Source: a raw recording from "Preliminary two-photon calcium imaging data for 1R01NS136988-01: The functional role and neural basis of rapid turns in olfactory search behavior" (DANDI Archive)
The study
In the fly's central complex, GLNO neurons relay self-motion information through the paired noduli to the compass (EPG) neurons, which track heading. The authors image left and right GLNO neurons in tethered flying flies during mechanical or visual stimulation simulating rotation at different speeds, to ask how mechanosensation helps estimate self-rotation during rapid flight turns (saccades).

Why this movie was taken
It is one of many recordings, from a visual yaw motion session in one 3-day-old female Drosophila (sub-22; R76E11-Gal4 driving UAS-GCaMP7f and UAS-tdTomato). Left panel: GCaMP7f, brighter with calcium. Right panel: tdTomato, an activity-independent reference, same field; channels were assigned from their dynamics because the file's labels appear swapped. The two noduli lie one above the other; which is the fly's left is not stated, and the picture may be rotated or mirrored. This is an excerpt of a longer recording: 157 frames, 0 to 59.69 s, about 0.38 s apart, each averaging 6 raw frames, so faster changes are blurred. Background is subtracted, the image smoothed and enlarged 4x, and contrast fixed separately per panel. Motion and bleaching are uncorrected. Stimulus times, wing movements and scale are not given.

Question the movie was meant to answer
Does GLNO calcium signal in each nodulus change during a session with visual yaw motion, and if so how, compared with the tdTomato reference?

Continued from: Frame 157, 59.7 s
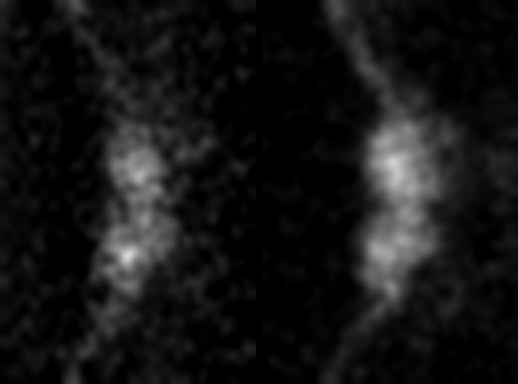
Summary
GLNO neurons carry self-rotation signals into the paired noduli. Other work shows that they contact PEN neurons there and are likely inhibitory (PMC9477501), and that PEN neurons, which shift the EPG heading signal, flip-flop between the noduli as walking flies turn (PMC5440168). A left-right difference in GLNO activity could therefore tell the compass which way the fly rotates.

Here the two sides mostly took turns (correlation about -0.5). After quick exchanges in the first two seconds, with the lower leading at 1.1 s, the upper nodulus held the lead to 4.6 s, and both were quiet by 5.7 s. After joint activity at 6.1 s, dominance alternated in bouts of about one to several seconds: lower at 8.8, 11.9 and 14.5 s, upper at 9.6, 13.4 and 16.1 s. Upper drive then tapered with only a weak lower response, until both rose at 21.0 s. Alternation continued, interrupted by overlap (24.9 s, and 31.4 to 33.3 s with rapid lead changes) and weak, balanced states (36.3, 48.2 s). The upper side switched on within a second near 52 s and held to about 56 s, followed by rapid switches to 59.7 s. Opposed rotation input riding on a variable shared drive probably explains this pattern.

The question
Partly. GLNO calcium clearly changes in both noduli during this session, mostly in opposition. GCaMP7f often doubles or halves, while tdTomato varies by roughly 15%. Each side's tdTomato follows its own GCaMP7f, which suggests some GCaMP7f light in that channel more than focus, so tdTomato is not a perfectly independent reference. In the step from 57.0 to 57.4 s upper tdTomato even rises as upper calcium falls. Joint activity at 6.1 and 21.0 s shows that opposition is not obligatory; brain movement dimmed tdTomato at 21.0 s relative to its calcium-linked level, so it did not create that rise. No regular rhythm stands out: a weak 6 s component is within what irregular alternation would give. Another fly in a visual session and one in a mechanosensory session show similar opposition, so the pattern is not special to visual yaw. Without stimulus and wing records, the movie cannot show that visual yaw caused any change, nor which direction or speed each side encodes.

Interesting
1. The two sides can be strongly active together, most persistently from 31.4 to 33.3 s while the lead changed about every second. A shared drive, perhaps flight state, may add to the directional signal. Brain movement is a poor explanation: joint activity met a large shift at 6.1 and 21.0 s, but equal or larger shifts at 14.5, 26.4 and 28.3 s came with one side active almost alone. Confidence is moderate for shared activity, low for its cause, because averaging may blend fast exchanges. Faster imaging with wingbeat recording would test it.

2. Loss of activity on one side did not promptly recruit the other (5.0 to 5.7 s, 30.2 to 30.6 s, 39.8 to 40.2 s). Each side probably receives separate drive, so simple release from crossed inhibition fits poorly. Confidence is low to moderate: the delays are about a second or less, the lower side rose weakly at 18.7 s as the upper declined, and inhibition that grows with activity remains possible. Silencing GLNO neurons on one side while imaging the other would test it.

3. Several handovers combined a slow fall with a fast rise (near 13, 40 and 57 s), but the swap by 58.9 s was quick on both sides. Firing may taper as rotation slows and then reverse abruptly. Confidence is low to moderate, because indicator decay and averaging contribute. Electrophysiology or faster imaging during known yaw steps and ramps would test it.

